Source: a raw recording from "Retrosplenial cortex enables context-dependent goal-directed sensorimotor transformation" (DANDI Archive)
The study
Thirsty head-fixed mice learn to lick for water within 1 s of a 3 ms deflection of one whisker, but only while one of two background noises plays (alternating every 20 trials). Licking after a 10 ms tone is always rewarded. The authors ask how context changes the flow of cortical activity from sensation to movement.

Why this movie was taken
It is one of many recordings in the collection, not chosen for its content. Awake mouse PB190 expresses jRGECO1a (brighter means more neuronal population calcium); the exact line is inferred. Single-panel widefield dF/F of left dorsal cortex through the cleared skull; anterior right, lateral up, midline at the bottom. Approximate atlas positions (% from left, % from top): whisker S1 36,42; whisker S2 34,26; auditory 26,18; tongue/jaw S1 61,41; tongue/jaw M1 74,52; anterolateral motor 80,66; whisker M1/M2 70,81; retrosplenial 43,90. Whisker deflections at 2.9, 13.3 and 20.6 s, no lick response recorded; background noise not stated, other movements not listed. 200 frames, 0.15 s apart (15 raw frames averaged), 0 to 29.85 s. Each pixel's 25th percentile is subtracted; black -2.5%, white +15.9%. No haemodynamic, motion or bleaching correction; blood volume also alters brightness. Single cells are unresolved; the top right corner is outside the brain and can flicker.

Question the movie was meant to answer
Does cortical brightness change around the whisker deflections or at other times, and if so where and when?

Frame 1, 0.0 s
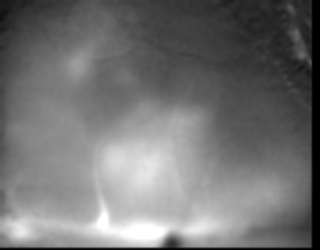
The dorsal cortex of this awake mouse is a sheet of linked sensory, association and motor areas, seen here as pooled jRGECO1a calcium from many neurons and their processes. Known circuitry carries a whisker deflection through brainstem and thalamus to whisker S1 and S2, then on to whisker motor cortex; tongue/jaw and anterolateral motor areas help turn it into licking. The experiment asks how background sound gates that route, and the first test comes at 2.9 s.

Before any stimulus, the cortex is already unevenly active. Calcium is raised above each area's own low baseline in a double patch medial to whisker S1, probably trunk and limb somatosensory cortex and neighbouring parietal cortex (about 13%), with a weaker extension forward toward forelimb and mouth regions. Medial frontal cortex, including the whisker motor region, is also clearly raised (about 10%), whereas whisker S1 is comparatively dim (about 6%). A small focus lies near auditory cortex, where ongoing noise could contribute. This pattern might accompany a posture or limb movement, or spontaneous activity; neither can be checked here.

The strongest signal follows the midline and a tapering branch joining it, which fits the sagittal sinus and a draining vein. Blood volume or brain motion probably contributes there, so I would not read it as retrosplenial firing.

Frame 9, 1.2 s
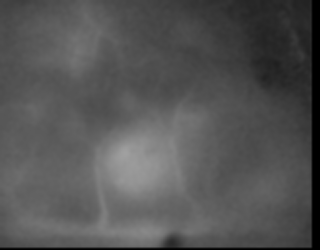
The cortex is settling out of a widespread active state. Brightness falls across nearly all areas within 1.2 s, as expected if neurons fire less and their calcium is pumped out while jRGECO1a releases it over hundreds of milliseconds. A movement or arousal episode begun before the recording could be ending, although blood volume may share in so broad a decline.

The areas do not fall equally. Presumed trunk and limb cortex holds at about 13% until 0.9 s, while its forward extension and medial frontal cortex are already fading. It then declines too, and its two foci part: the anterior one loses its edge first, so the rounded patch left at 1.2 s is centred farther back, toward parietal cortex. The compact focus near auditory cortex becomes a broader, more lateral patch around 0.8 to 1.1 s, then weakens, so activity there shifts rather than simply decaying.

The midline sinus and its branch dim by 0.5 s, rebound at 0.6 to 0.8 s, then drop. Such abrupt reversals favour small brain movements over slow blood-volume change. With no deflection yet, this changing background is what the whisker response must be judged against.

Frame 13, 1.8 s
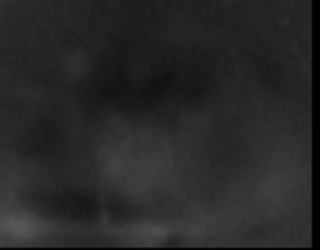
The cortex drops from its active state into a quiet one, and the areas get there at different times. Lateral somatosensory cortex, from the whisker S1/S2 region toward the mouth areas, darkens first. The presumed trunk and limb patch stays bright until about 1.4 s, then loses most of its signal by 1.8 s. That delay suggests its neurons kept firing locally after their neighbours quietened, perhaps with the end of a limb or posture movement. The steep fall is close to what jRGECO1a's own decay allows, so firing probably stopped rather abruptly, though blood volume or motion could add to it.

The patch near auditory cortex shrinks to a small focus at 1.5 s before fading. At the posterior midline, a spot stands out from 1.5 to 1.7 s while most of the cortex dims; posterior retrosplenial activity or the sinus could explain it. Adjacent retrosplenial cortex darkens by 1.8 s.

Whisker cortex now lies near its low baseline, 1.1 s before the deflection, so a response should be easier to see if this lasts.

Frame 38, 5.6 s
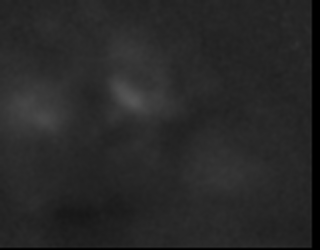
Whisker S1 answers the first deflection with a small, brief, local response. In the first full frame after the touch, at 3.0 s, a focus appears at its mapped position, about 0.9% above its surroundings, where nothing stood out during the preceding 0.3 s; it is almost gone by 3.2 s. In another session from this mouse, touches light the same spot, so a thalamic volley is the likely source. No clear spread to whisker motor cortex follows.

Posterior cortex, probably visual, changes more, but its rise begins by 2.7 s, before the touch, so it is ongoing activity rather than an echo. It stays above 2% at times until 4.4 s. Orofacial cortex meanwhile alternates between bursts and pauses: tongue/jaw S1 reaches 3.6% at 4.7 s, then orofacial and frontal cortex dips deeply from 5.0 to 5.3 s and partly recovers.

As orofacial cortex dips, the neighbouring lateral somatosensory cortex becomes active and whisker S1 reaches 2.4% at 5.3 s. By 5.6 s this has shrunk to an elongated band at the anterior edge of whisker S1. Coming over 2 s after the touch, it is probably self-generated whisking or spontaneous activity. The midline sinus and two branches fade together between 3.6 and 4.1 s, supporting a vascular or motion origin.

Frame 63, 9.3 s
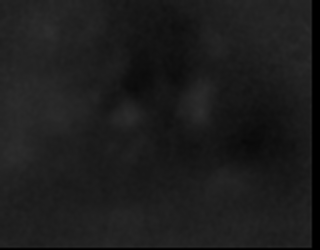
The cortex passes through a strong, fluctuating episode and then into a quiet state, with no whisker deflection since 2.9 s. At 5.7 to 6.0 s posterior, probably visual, cortex rises to almost 5% together with the somatosensory cortex between whisker S1 and tongue/jaw S1. Activity then alternates along that lateral strip: it reaches tongue/jaw S1 at 6.3 to 6.5 s, forms an arc around a dimmer lateral patch at 6.8 s, returns to tongue/jaw S1 at 7.1 s (5.4%), and concentrates near whisker S2 at 7.4 s. At 7.5 s whisker S1, a far lateral focus, tongue/jaw S1 and whisker motor cortex are raised together. Self-generated whisking and mouth movement could drive these areas jointly, but a spontaneous or arousal-related wave is possible, and blood volume could add to the general rise.

The episode does not end in one sweep. Tongue/jaw S1 is bright at 8.1 s while whisker S1 has mostly faded, but whisker S1 returns strongly in a band at 8.4 s (3.0%) before lateral cortex falls by 8.7 s. Orofacial and tongue/jaw motor cortex then dip to the display floor in places at 9.0 s and are recovering by 9.3 s. Several of these uncued events exceed the touch response at 3.0 s.

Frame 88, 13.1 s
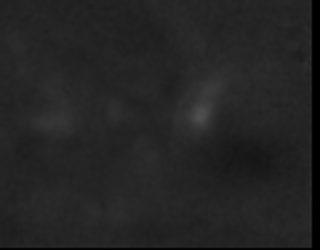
The orofacial sensorimotor cortex produces its largest episode so far, and no whisker deflection triggers it. At 9.9 s activity rises beside tongue/jaw S1, with a weak chain reaching anterolateral motor cortex, and it moves to lateral somatosensory cortex at 10.1 to 10.4 s. At 10.7 s tongue/jaw S1 and M1 drop to the display floor.

From 11.0 s the whole lateral-to-frontal band is active, taking in tongue/jaw S1, tongue/jaw M1 and neighbouring anterolateral motor cortex. Whisker S1 shows a small focus at 11.0 to 11.1 s, without a touch. The band lapses at 11.4 s, then peaks at 11.7 to 12.0 s (6.2% in tongue/jaw S1), while whisker S1, whisker motor cortex and posterior areas stay dim. Such joint recruitment fits mouth or tongue movement, possibly uncued licking, which I cannot verify. The sharp regional limits argue against a global blood-volume change.

From 12.2 to 12.5 s activity concentrates in a compact focus at the anteromedial edge of tongue/jaw S1, perhaps bordering forelimb cortex. The band returns once at 12.8 s and has collapsed by 13.1 s, leaving that focus fading and anterolateral cortex in a dip. Whisker S1 rises briefly to 2% at 12.9 s and is back below 1% by 13.1 s, 0.2 s before the second deflection.

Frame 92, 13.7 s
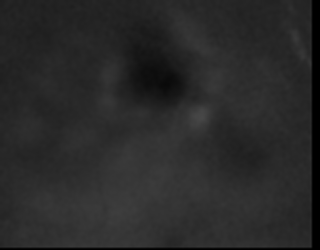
Whisker S1 gives a small, local response to the second deflection. At 13.3 s, in the first frame after the touch, a focus appears at the same spot as at 3.0 s and of similar size, about 0.9% above its surroundings, with a short anteromedial tail; it has largely faded by 13.5 s. A much fainter spot was there at 13.1 s, but the repeated place and timing favour a thalamic volley. Whisker motor cortex shows no matching focus.

The orofacial and frontal band brightens at 13.2 s, drops at 13.3 s, returns at 13.5 s and fades by 13.7 s. Published half-decays of jRGECO1a range from 0.39 s after viral delivery (PMC4846379) to 0.11 to 0.18 s in Thy1 lines (PMC6181368), so much of this alternation could follow real bursts and pauses. Trained mice can suppress orofacial cortex briefly after a whisker cue (PMC8285666), which the drop at 13.3 s resembles, but a similar plunge at 10.7 s had no touch.

Cortex between whisker and tongue/jaw S1 darkens sharply from 13.2 s and stays low, probably through reduced firing, with blood volume or displacement possible. The focus at tongue/jaw S1's edge persists throughout. By 13.7 s presumed trunk and limb, medial frontal and medial posterior cortex all begin to rise.

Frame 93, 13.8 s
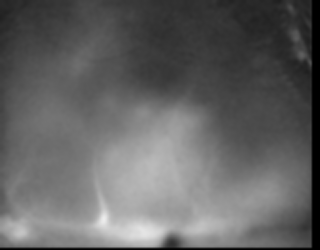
The mouse's medial cortex abruptly enters a broadly active state, about 0.5 s after the second deflection. Within one 0.15 s step, presumed trunk and limb cortex brightens most. Medial frontal cortex, including the whisker motor region, and posterior cortex also rise, and a small focus appears near auditory cortex. Whisker S1 rises only moderately, while tongue/jaw M1 and anterolateral cortex stay relatively dim. This does not look like a touch signal spreading outward from whisker S1, nor like the earlier orofacial band.

The layout closely resembles the state at 0.0 s, so the cortex probably re-enters the same state, perhaps with a body movement or arousal. The deflection might have provoked it, but no comparable surge followed the first.

jRGECO1a can rise this fast, whereas a blood-volume response to new firing would normally take longer. The midline sinus and its branch flare in the same step, however, so brain motion probably adds to the jump.

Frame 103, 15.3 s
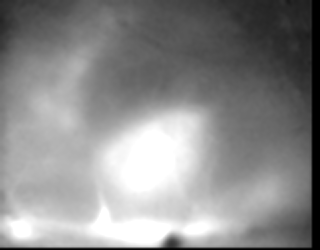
Presumed trunk and limb cortex first peaks and narrows its activity, then surges to the strongest cortical signal so far. The broad active state grows for one more step, to 14.0 s, and then contracts by 14.3 s to two adjoining foci, probably hindlimb and trunk cortex and its posterior neighbour, while the anterior part, perhaps forelimb cortex, fades. The patch weakens to about 9% by 14.7 s, begins recovering at 14.8 s, and exceeds the +15.9% display limit from 15.2 s, as the forward part rejoins. Such recruitment would fit renewed limb or trunk movement, though no behaviour is available to confirm it.

Posterior lateral cortex, probably visual, and the focus near auditory cortex follow a similar cycle, which suggests a shared arousal or movement signal. Medial frontal cortex also brightens by 15.3 s, while whisker S1 stays comparatively dim, so a late touch response is unlikely.

The midline sinus nearly disappears at 14.3 to 14.8 s while the patch persists, supporting a neuronal source for the patch. Both flare together afterwards, so motion or blood volume may inflate the final surge.

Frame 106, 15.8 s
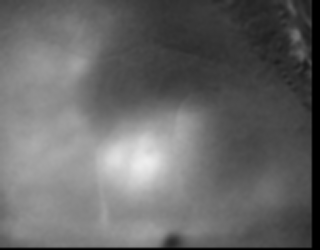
The surge begins to recede, but presumed trunk and limb cortex gives up little of it. Its core is still about 14% above baseline at 15.8 s, after exceeding the display limit until 15.5 s, so how far it has fallen cannot be told. Its forward part, perhaps forelimb cortex, drops from 13% to 8%. The core resolves by 15.6 s into a main focus and a smaller posterior one, perhaps hindlimb/trunk and neighbouring parietal cortex. These populations are probably recruited together while the forward one falls silent earlier, although the saturated display may have hidden the two foci before.

Medial frontal cortex also fades, and whisker S1 darkens further, giving no sign of a late touch response. Posterior cortex, probably visual, barely changes, and cortex near the auditory area peaks a step later, at 15.5 s, before declining, which would fit a lingering arousal or sensory state.

The midline sinus collapses much faster than the patch, which supports a motion or vascular part in its flare. Fine vessel edges sharpen from 15.5 s, suggesting the brain shifts slightly, so some of the dimming may be displacement.

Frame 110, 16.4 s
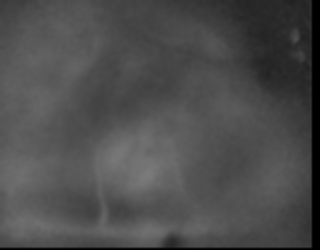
The cortex leaves its broadly active state, and the contrast between areas nearly disappears. Presumed trunk and limb cortex still holds its two foci at 15.9 s (about 14%), then falls to 8% by 16.2 s and 6% by 16.4 s, which suggests its neurons largely stop firing and jRGECO1a unloads. Both foci remain faintly visible at 16.4 s, supporting two neighbouring populations rather than one.

Posterior cortex, probably visual, dims mainly after 16.1 s, almost in step with the trunk patch. A far lateral patch near auditory cortex stays distinct until 16.2 s, so the lingering state noted at 15.8 s lasts only briefly. Orofacial and medial frontal cortex and, slightly, whisker S1 brighten until 16.1 s and then fall with the rest.

The midline sinus and its branches flare over the same interval, peaking at 16.1 s while the trunk patch is already fading, then collapse within 0.3 s. This opposite timing again points to motion or vascular change, which may also explain the brief orofacial and frontal lightening. Increased blood volume after the surge could absorb light and deepen the general decline.

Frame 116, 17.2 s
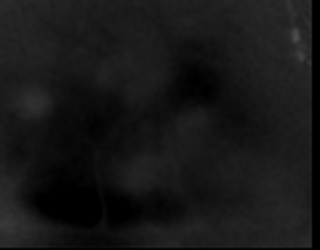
The cortex settles into a quiet state, with most areas near or below their own low baseline by 17.2 s. Presumed trunk and limb cortex is the last region to let go: its patch outlasts the general decline through 16.6 s, then fades to a faint remnant, as expected if firing stays low while jRGECO1a unloads.

Two regions go lowest. Tongue/jaw S1 darkens from 16.8 s, so orofacial cortex does not keep the brief lightening seen at 16.1 s. Cortex beside the posterior midline, probably retrosplenial and medial visual, dips at 16.6 s, partly recovers, then reaches the display floor at 17.2 s. Reduced firing could explain both. Delayed blood volume could contribute, but local vasodilation alone should darken the patch that surged most. Vessel edges beside tongue/jaw S1 keep motion or vascular change possible.

Small foci appear near whisker S1 at 17.1 s and in posterior lateral cortex, probably visual, at 17.2 s, perhaps brief spontaneous activity. No deflection accompanies them.

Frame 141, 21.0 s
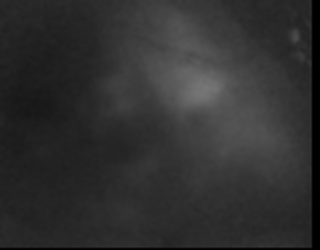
Whisker S1 gives its clearest touch response so far, beside an orofacial episode that began before the touch. At 20.7 s, 0.1 s after the third deflection, a focus appears at the spot that responded at 3.0 and 13.3 s, about 1.2% above its surroundings. Whisker S1 reaches 3.0% at 20.9 s, partly through activity next to it, and fades by 21.0 s. The repeated place and timing favour a thalamic volley. Whisker motor cortex barely changes.

Orofacial and posterior lateral cortex first sink to the display floor at 17.6 to 17.7 s, the widest trough yet. The posterior dip lifts at 18.0 s, returns from 18.3 s in probable visual cortex, and lifts again by 19 s. Reduced firing or delayed blood volume could explain it. Tongue/jaw S1 flickers on at 18.6 and 19.1 s and rises from 19.5 s. By 20.4 s a strong band (7.6% in tongue/jaw S1) joins it to far lateral cortex, tongue/jaw M1 and anterolateral cortex, fitting mouth movement, perhaps uncued licking. The midline sinus does not flare, so neurons probably drive much of it.

Between 20.4 and 20.6 s the band shrinks to a compact lateral focus. A brief orofacial suppression after the whisker cue is possible, but similar drops occur without touch.

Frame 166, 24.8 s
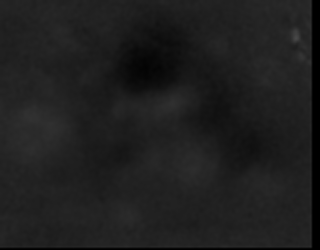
The orofacial sensorimotor cortex keeps alternating between bursts and deep pauses after the third deflection. Tongue/jaw S1 and the cortex lateral to it burst at 21.3 s, fade by 21.8 s, and burst again at 22.1 to 22.4 s (6.9%) and 22.7 s, with a strip through tongue/jaw M1 and anterolateral cortex, perhaps in repeated mouth movement or licking. A small spot near whisker S2 at 22.2 s comes 1.6 s after the touch, too late for a direct volley.

The strip is gone at 22.8 s, when cortex between whisker S2 and tongue/jaw S1 dips. A smaller burst at 23.1 s leads into a trough at 23.6 s, when much of the strip lies below the display floor. Within one 0.15 s step it reverses into a strong burst at 23.7 to 23.9 s, led by lateral somatosensory cortex (about 8%), with tongue/jaw S1 reaching 6% and anterolateral cortex 4%. Another burst at 24.6 s gives way to a lateral dip at 24.8 s.

Slow blood-volume change cannot reverse this fast, and a tdTomato mouse filmed the same way shows no local swings of this size. Neuronal bursts and pauses are therefore likelier, though motion is not excluded. Presumed trunk and limb cortex stays near baseline throughout.

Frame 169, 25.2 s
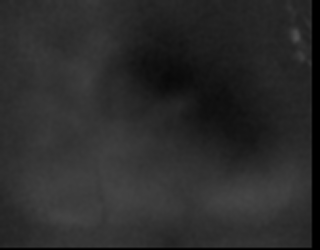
The cortex splits into two opposing domains: medial frontal and posterior areas become active while orofacial cortex is held low. By 25.2 s a mild rise covers medial frontal cortex, including the whisker motor region, and much of medial posterior cortex. The midline sinus does not flare, so neurons probably contribute, perhaps with rising arousal or whisking. Unlike at 13.8 s, presumed trunk and limb cortex does not lead.

At 24.9 s the dip extends from lateral somatosensory cortex through tongue/jaw S1 into M1. It breaks into two pockets at 25.1 s as tongue/jaw S1 lightens, then rejoins at 25.2 s. Orofacial cortex thus continues its quick alternation, but without another burst.

Small foci at anterior whisker S1 and behind whisker S2 stand out at 24.9 s, blurring by 25.2 s. Coming 4.3 s after the deflection, they are probably spontaneous or whisking-related.

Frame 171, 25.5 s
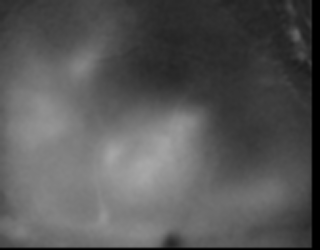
The mouse's medial and posterior cortex re-enters the broadly active state seen at 0.0 and 13.8 s, this time 4.6 to 4.9 s after the last deflection. An internally generated or movement-related switch therefore seems likelier, and a touch trigger for the 13.8 s surge less so.

Presumed trunk and limb cortex leads by 25.4 s, so the mild rise at 25.2 s was probably its lead-in. Posterior lateral cortex, probably visual, and medial frontal cortex rise in the same step, to about 4%. By 25.5 s the trunk and limb activity forms a ridge reaching forward and laterally, perhaps into forelimb cortex, plus a separate posterior focus near parietal cortex, again suggesting neighbouring populations. A focus between auditory cortex and whisker S2 also becomes distinct, and posterior lateral cortex doubles. Medial frontal cortex rises more modestly, while whisker S1 stays comparatively dim and orofacial cortex lifts only slightly from its trough.

A vessel branch turns from dark to bright and a dark midline spot deepens, so motion or blood volume probably adds to the jump, but the midline sinus does not dominate as before.

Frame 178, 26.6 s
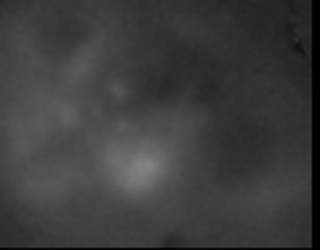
The mouse's cortex leaves its broadly active state unevenly. Medial frontal cortex halves between 25.8 and 26.1 s and posterior cortex, probably visual, begins to decline, while the forward ridge fades more slowly, and the core in presumed trunk and limb cortex and its posterior companion near parietal cortex stay bright to 26.1 s. As after the 15.3 s surge, the forward part goes before the core. The areas are probably recruited together but the core keeps firing longer, with jRGECO1a unloading elsewhere. The focus near auditory cortex declines gradually.

By 26.6 s the two foci also part: the posterior one has nearly faded, whereas the core stops falling and lifts slightly, perhaps from renewed firing. Small foci appear along the edges of whisker S1 and in posterior cortex, but 6 s after the deflection they are probably spontaneous or whisking-related.

The midline sinus does flare strongly after all, at 25.8 s, then vanishes by 26.1 s while the core persists. Motion or vascular change therefore probably inflates the late peak, but does not explain the core.

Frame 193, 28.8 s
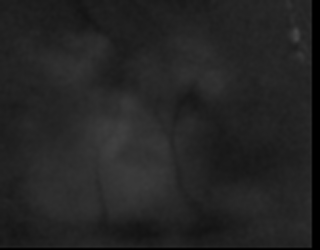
The cortex completes its return to a quiet state, but its areas do not fall silent together. The core in presumed trunk and limb cortex loses most of its signal by 27.0 s, so its lift at 26.6 s was not lasting renewed firing. Two small foci at the edges of whisker S1 outlast that drop. Weak activity then forms an arc behind and medial to whisker S1 at 27.3 s, narrows to one focus at 27.6 s, and by 28.1 s lies near whisker S1, with another patch lateral to tongue/jaw S1. Over 6 s after the last deflection, this is probably spontaneous or whisking-related.

Lateral and frontal cortex reach their lowest at 28.5 s, then whisker-to-trunk cortex and far lateral cortex near the auditory area recover slightly. Dark vessel branches emerge from 28.5 s and sharpen by 28.8 s. Delayed dilation after the 25.5 s surge could increase absorption there, or the brain may shift, so the trough is not purely reduced firing.

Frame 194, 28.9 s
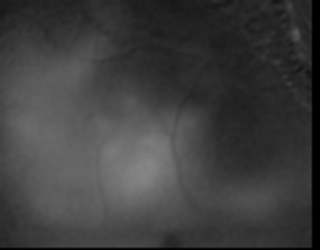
The mouse's medial and posterior cortex switches back into the broadly active state within one 0.15 s step, 8.3 s after the last deflection. With no touch to trigger it, this recurrence further favours a spontaneous, arousal-related or body-movement switch. Presumed trunk and limb cortex, which had begun to lift one step earlier, is again the most active, with a weaker strip across the neighbouring vessel, perhaps in forelimb cortex. Posterior cortex, probably visual, gains almost as much in the same step, a larger share than at the 25.4 s onset, and cortex toward the auditory area rises too. Medial frontal cortex rises modestly, whereas whisker S1 lags and orofacial cortex stays low, so the sensorimotor map divides along the same lines as before.

The speed suits a synchronous burst of firing reported by jRGECO1a better than a blood-volume change. The vessels stay dark and the midline sinus does not flare, which supports a neuronal source, although new texture beyond the brain edge and sharper vessel lines suggest that some motion accompanies it.

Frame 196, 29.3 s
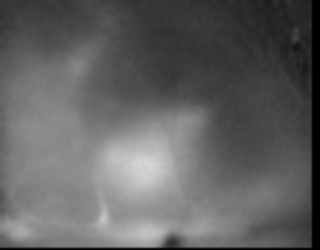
The mouse's cortex builds its broadly active state over about 0.3 s rather than finishing the switch in one step, as expected if neurons keep firing and jRGECO1a calcium accumulates. Presumed trunk and limb cortex climbs most, to about 12.5%. Its core and the smaller posterior focus near parietal cortex are distinct at 29.1 s and nearly merge by 29.3 s, so the two populations again seem to be recruited together. The strip in probable forelimb cortex strengthens too, and a focus between auditory cortex and whisker S2 appears at 29.1 s and persists, matching the 25.5 s layout. Whisker S1 stays comparatively dim with no touch to explain the episode.

The midline sinus and its branch flare only at 29.3 s, after the cortical rise, as they did at 25.8 s. Body movement following the firing could shift the brain, or vessels could be changing. Medial frontal and anterolateral cortex gain most in that same step, so part of their late rise may not be neuronal. Orofacial cortex climbs more evenly, with its larger gain before the flare.

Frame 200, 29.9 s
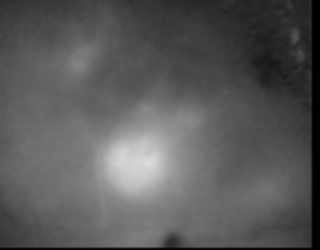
The mouse's cortex partly narrows its broadly active state, while presumed trunk and limb cortex keeps firing. Its core stays at 12 to 13% after 29.3 s, and its posterior companion brightens to equal it, so the two foci end side by side in one rounded patch. The strip in probable forelimb cortex holds to 29.6 s, weakens, and recovers slightly in the last frame. Posterior cortex, probably visual, fades mainly from 29.6 to 29.7 s, whereas the focus between auditory cortex and whisker S2 persists. The contraction resembles that after 14.0 s and probably reflects longer-lasting drive to the two foci, perhaps from limb or body movement.

The midline sinus and its branch largely collapse by 29.7 s while the patch strengthens, so motion or blood volume cannot easily explain it.

Whisker S1 is at 4.9%, no higher than at 29.3 s, so it only shares the general rise, over 9 s after touch. The recording ends mid-episode. Its largest cortical changes are uncued; touch responses in whisker S1 are small and brief but recur at the same spot after all three deflections, with no demonstrable spread to whisker motor cortex.

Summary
Dorsal cortex links sensory and motor areas. Known pathways carry whisker touch through thalamus to whisker S1 and S2, then to motor cortex. jRGECO1a reports pooled calcium here, mixed with blood-volume and motion effects.

Over 30 s the cortex moved between quiet periods and two recurring active patterns. In one, presumed trunk and limb cortex led, with medial frontal and posterior areas raised and whisker S1 comparatively dim (0.0 to 1.7, 13.8 to 16.4, 25.4 to 26.7 and 28.9 to 29.9 s). In the other, tongue/jaw S1 and M1 and anterolateral motor cortex alternated between bursts and deep pauses lasting a few tenths of a second (bursts at 11.7 to 12.8, 20.4, 21.3, 22.1 to 22.7, 23.9 and 24.6 s; pauses reaching the display floor at 10.7, 17.7 and 23.6 s). Between 5.3 and 8.6 s, whisker S1 joined a separate, wider sensorimotor episode.

Trunk and limb cortex usually stayed active longest, and the cortex then fell near baseline (1.8, 17.2 and 28.5 s). The recording ends during a trunk and limb episode.

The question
Yes, at both times, but unequally. After all three deflections whisker S1 brightens at one spot, in the first full frame after touch (3.0, 13.3 and 20.7 s), by 0.9, 0.9 and 1.2% above its surroundings, mostly for one or two frames. Touches in another session from this mouse light the same spot, and steps this large rarely occur there by chance, although two uncued ones do (6.5 and 11.0 s). I saw no clear spread to whisker motor cortex.

Larger changes come at other times, in trunk and limb, medial frontal and posterior cortex (0.0, 15.3, 25.5 and 29.9 s) and in orofacial cortex. Orofacial cortex dropped sharply right after the second touch and around the third, which resembles the brief suppression reported in trained mice (PMC8285666), but five similar drops had no touch. The 13.8 s surge follows a touch; similar surges did not. Three uncorrected trials with unknown noise cannot test context.

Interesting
1. The trunk and limb pattern and the orofacial pattern exclude each other. Tongue/jaw S1 rises with the general level in trunk and limb episodes but hardly exceeds the field average, and its rapid alternation almost stops. They could be separate movement programmes or competing cortical states. A tdTomato mouse filmed the same way shows much smaller local swings, so I am fairly sure that the alternation is largely neuronal, less of its cause. Face and body video, many more episodes and haemodynamic correction would test this.

2. A small focus between auditory cortex and whisker S2 accompanies trunk and limb activity (0.0, 25.5 and 29.9 s) and is absent at 13.1 s. It might be the body representation in secondary somatosensory cortex, or an auditory response to sound the mouse makes. I am fairly sure it recurs, unsure of its identity. Mapping with limb touch and tones, then silencing trunk and limb S1, would help.

3. Presumed trunk and limb cortex contains two foci at nearly the same places in every episode (0.0, 14.4, 15.6 to 16.4, 26.1 and 29.9 s). Their balance changes: the posterior one lasts longer at 1.2 s, the anterior one at 26.6 s, and they are equal at 29.9 s. They may be neighbouring body or parietal populations with different drive. I am fairly sure of the foci; two-photon imaging with limb tracking could separate the populations.

